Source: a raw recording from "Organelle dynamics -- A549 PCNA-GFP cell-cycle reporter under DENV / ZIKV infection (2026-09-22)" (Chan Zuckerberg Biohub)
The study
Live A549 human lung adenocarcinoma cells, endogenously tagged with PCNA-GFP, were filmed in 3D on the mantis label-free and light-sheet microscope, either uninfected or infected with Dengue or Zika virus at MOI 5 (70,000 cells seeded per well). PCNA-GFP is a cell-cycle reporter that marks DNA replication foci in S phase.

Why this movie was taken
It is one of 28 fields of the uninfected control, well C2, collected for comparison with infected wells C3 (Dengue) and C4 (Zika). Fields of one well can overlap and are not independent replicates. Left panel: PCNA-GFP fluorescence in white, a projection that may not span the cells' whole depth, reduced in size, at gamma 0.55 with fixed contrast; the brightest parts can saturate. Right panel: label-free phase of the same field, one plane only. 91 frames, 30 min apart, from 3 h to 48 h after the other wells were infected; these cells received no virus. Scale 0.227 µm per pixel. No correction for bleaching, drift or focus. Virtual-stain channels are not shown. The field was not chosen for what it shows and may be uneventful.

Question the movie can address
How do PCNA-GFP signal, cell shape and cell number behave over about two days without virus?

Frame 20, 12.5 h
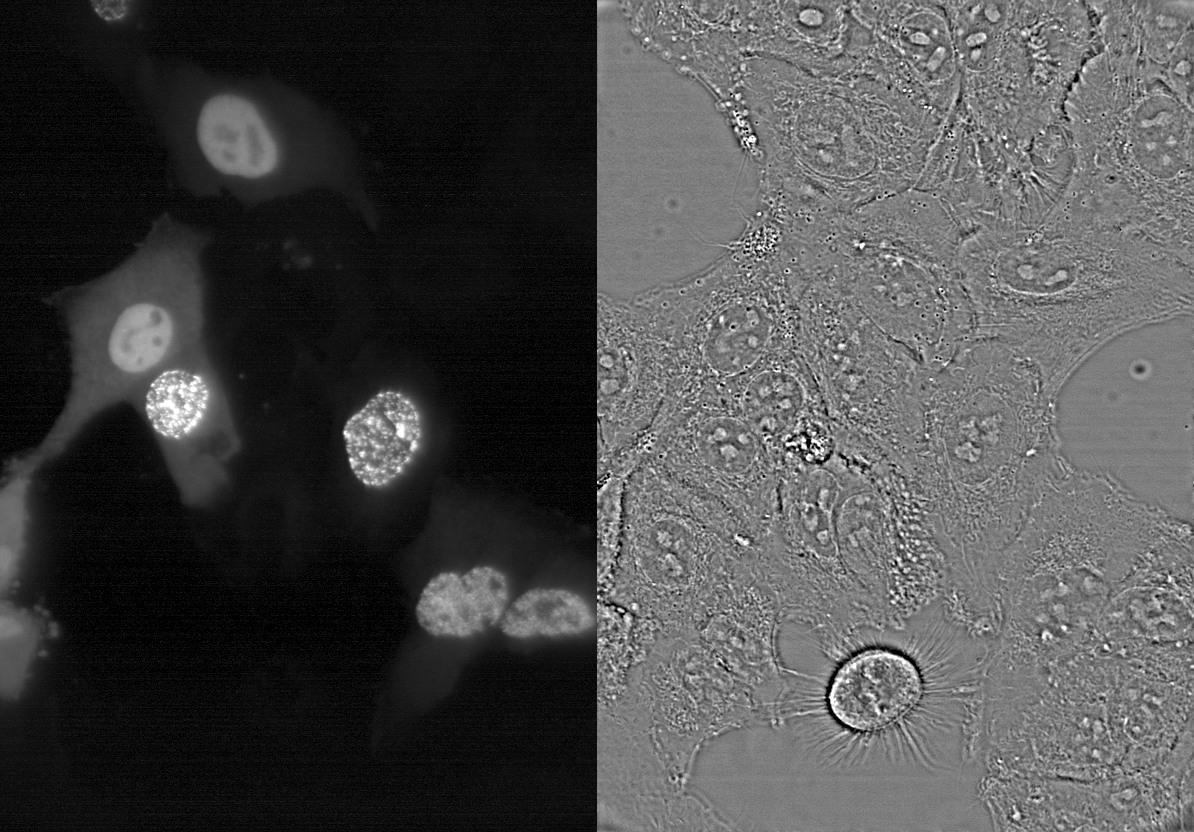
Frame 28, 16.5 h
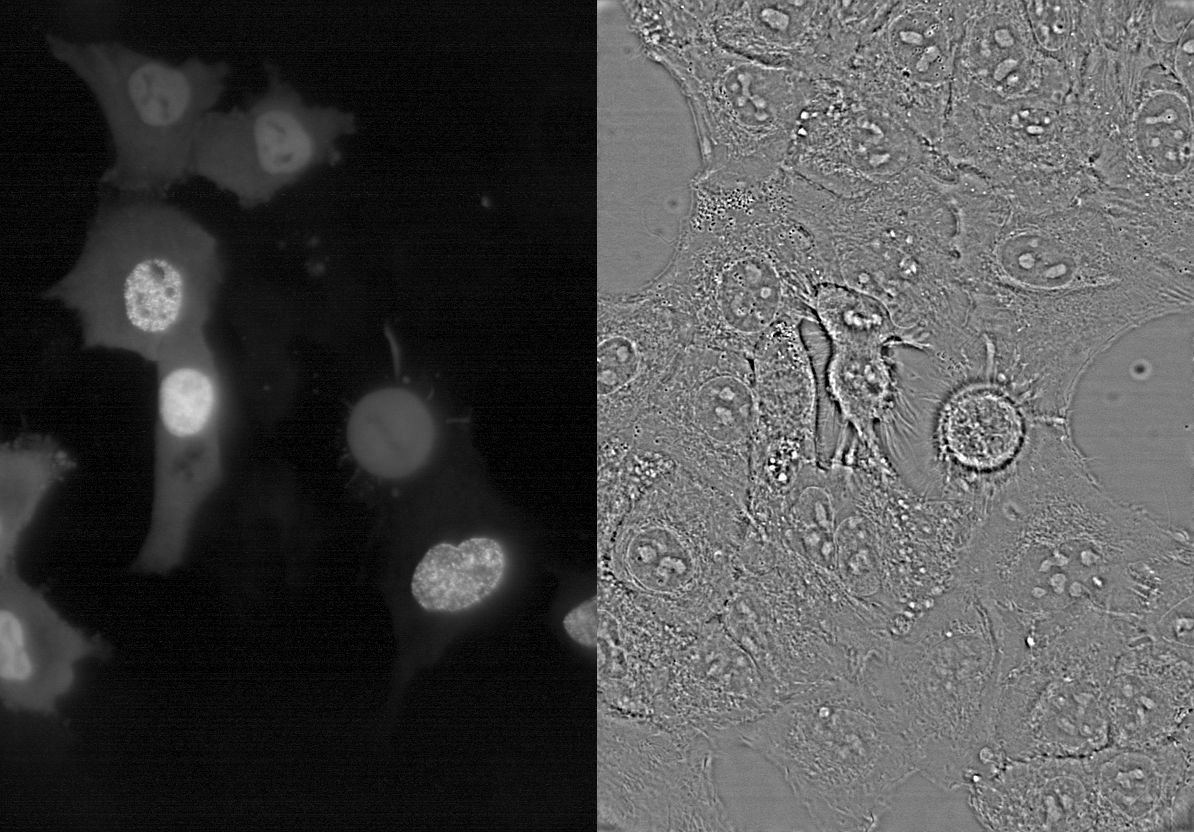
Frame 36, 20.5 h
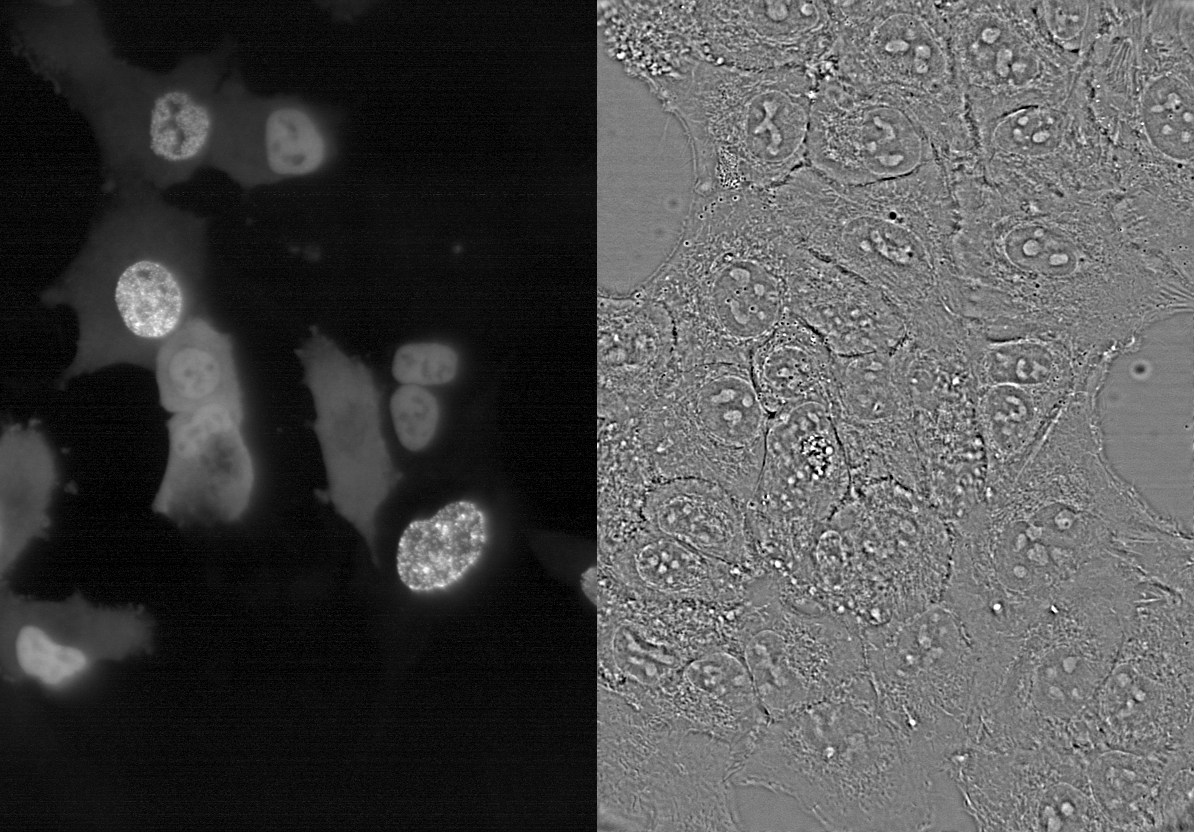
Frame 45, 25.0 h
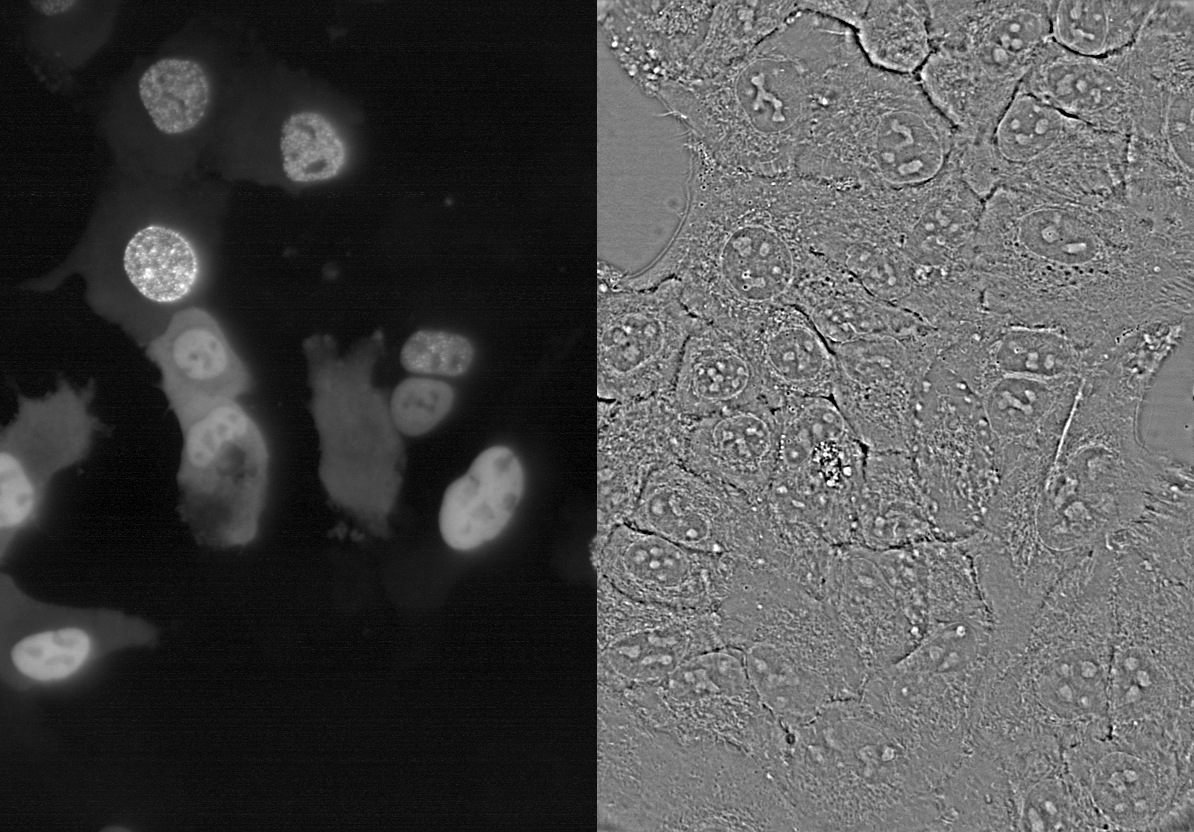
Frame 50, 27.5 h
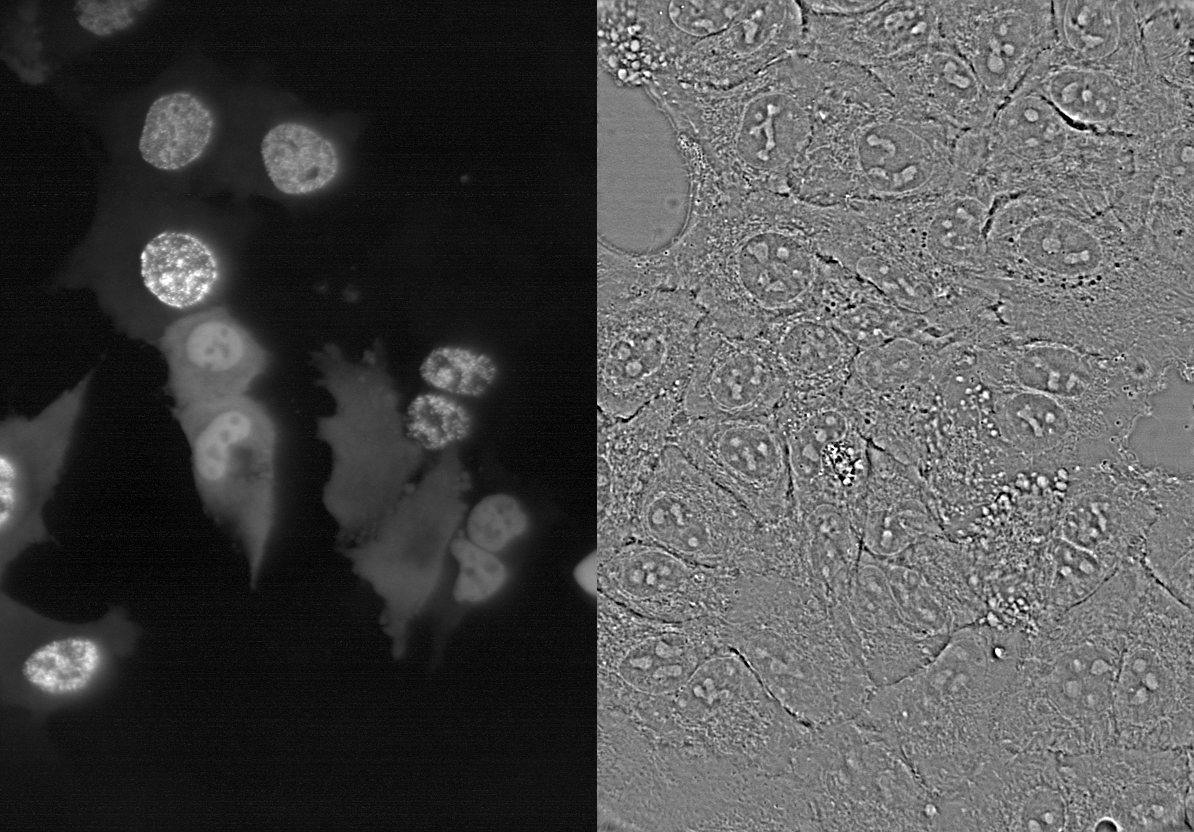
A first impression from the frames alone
Two neighbouring uninfected cells divide into a paired-nucleus body plus a nucleus-free cytoplasmic piece. Frames: both cells rounded with a faint PCNA-free bar, blebbed strongly as they cleaved, then showed two PCNA-positive nuclei side by side and a spread piece with no visible nucleus. That is 2 of about 11 labelled divisions followed, in adjacent cells, and the second mitotic cell rounded right beside the first nucleus-free piece. Established: unequal cortical pressure can destabilise or shift a furrow. Inference: the chromosomes segregated but the furrow cut off cytoplasm instead of separating the two sets. The repeat could reflect local mechanics, a shared clone defect, the PCNA tag or light stress. Such cells in a control matter if binucleation is later blamed on virus.

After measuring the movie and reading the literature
Some cell divisions leave a nucleus-free half
In uninfected lung cancer cells, 3 of roughly 38 labelled divisions, in 2 of 5 fields, pinched into two parts with both new nuclei on one side, while the other part stayed in place for at least 15 to 30 hours with no visible nucleus.

Whether the two nuclei share one cytoplasm, and whether chromosomes crossed the neck, could not be tested here: there is no membrane or DNA label, one phase plane, a projection, and 30 min between frames. What can be seen is the outcome. In 3 of about 38 labelled control divisions counted by eye, one rounded mother pinched with strong blebbing, two nuclei reformed side by side, and the remaining body had no visible nucleus (main movie; field 0112).

The empty body is unlikely to be an overlooked cell. It forms in view. The piece 1 GFP profile has no nuclear step, unlike a normal daughter's; piece 2 has only a PCNA-poor patch. Phase shows granules and no nucleoli, and both main-movie pieces persist to 48 h. In the one pair measured, cytoplasm beside the nuclei was three to ten times dimmer than the piece, which argues against free exchange.

Other evidence is mixed. In 2 of 2 measurable pairs both nuclei entered S phase within about 1 h, against about 3 h in one normal sister pair; one comparator is weak. Against a shared cytoplasm, a bright line lies between the nuclei in phase. It may be touching nuclear envelopes or a membrane, so two daughters plus a shed piece remains possible.

For mechanism, event 1 alone gives a hint: at 17.5 h a chromatin-like bar lies in the body that is empty at 18 h. Overlapping blebs in the projection could mimic it. Events 2 and 3 fit an off-centre furrow equally well. Mother nuclear size did not predict the outcome, and two cases in one field is compatible with chance, so neighbour mechanics or a clone defect is not needed.

No clear case was found in controls 0064 and 0061 or Zika 0107, nor in control 0084 at coarse sampling; dengue was not opened, so nothing is claimed about infected cells. The record reports no division outcome. The nearest opened paper, PMC5230765, shows oscillating furrows ending in two nuclei after anillin mutation, and PMC8065111 links unequal pressure to furrow failure. I place this as a new case of a known kind. Its use is a caution: nucleus-free pieces beside paired nuclei occur in this uninfected control, and all 28 control fields should be counted in 3D before blaming a virus.

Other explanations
1) Furrow or spindle off-centre from the start, no crossing (a sub-case of the class above): fits events 2 and 3 as well as late displacement; the bar argues against it only in event 1. 
2) Three-part outcome: two separate one-nucleus daughters plus a shed cytoplasmic body, about 15-20%. For: a bright line between the nuclei in phase in the pairs, which could be a membrane or touching nuclear envelopes. Against: near-simultaneous S phase in the 2 measurable pairs, with only one comparator pair; sisters can also be synchronous by chance. 
3) Unrelated cell taken for the piece: about 3%; it forms in view from the mitotic body in all three. 
4) Nucleus present but outside the projection or unlabelled: about 5%; labelled nuclei reappear within about 1 h in other daughters, phase shows none in its one plane. 
5) Dying fragment or bleb: unlikely for the two main-movie pieces, which spread and persist to 48 h. 
6) Projection, gamma, reduction or excerpting: these could create the frame-30 bar or hide a thin bridge or membrane; they are unlikely to create two nuclei beside a long-lasting PCNA-filled body in three cells. Splicing was not seen.

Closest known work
Nearest opened: PMC5230765 (passages): anillin mutants give oscillating furrows and then one cell with two nuclei. Same: unstable furrow, paired nuclei. Different: no nucleus-free piece in the passages read, and cells are perturbed. 
PMC8065111 (passages opened): unequal pressure between halves destabilises the furrow; polar blebs relieve it. PMC6933522 (passages opened): CLIC1/4 loss gives abnormal polar blebbing and furrow regression to multinucleated cells. PMC5691081 (passages opened): 4.0% binucleate in wild type, about 80% after anillin loss. PMC7500557 (abstract): experimentally enucleated cells. PMC11090133 (abstract): furrow regression in hepatocytes. From memory, not retrieved: Sedzinski 2011 and anillin-depletion work with chromatin moving between lobes and binucleate plus anucleate products. Left as new: only the sighting in 3 labelled, untreated A549 cells and the persistence of the piece.

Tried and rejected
Automated piece tracking, decay fits and partition totals: contours merged with neighbours, and summed signal rose from about 806 to 1802 between frames 28 and 33, so projected totals are not conserved and cannot give the share of cell in each piece. Mother nuclear size: no separation. S-phase tracks: pair 1 second nucleus lost after frame 46, pair 2 failed. Late main-field divisions at 31.5, 37.5 and 41 h: nuclei within apposed bodies, no nucleus-free piece. Field 0112 also has a very long mitosis followed by micronuclei, a different defect, which shows other mitotic errors occur in these controls.

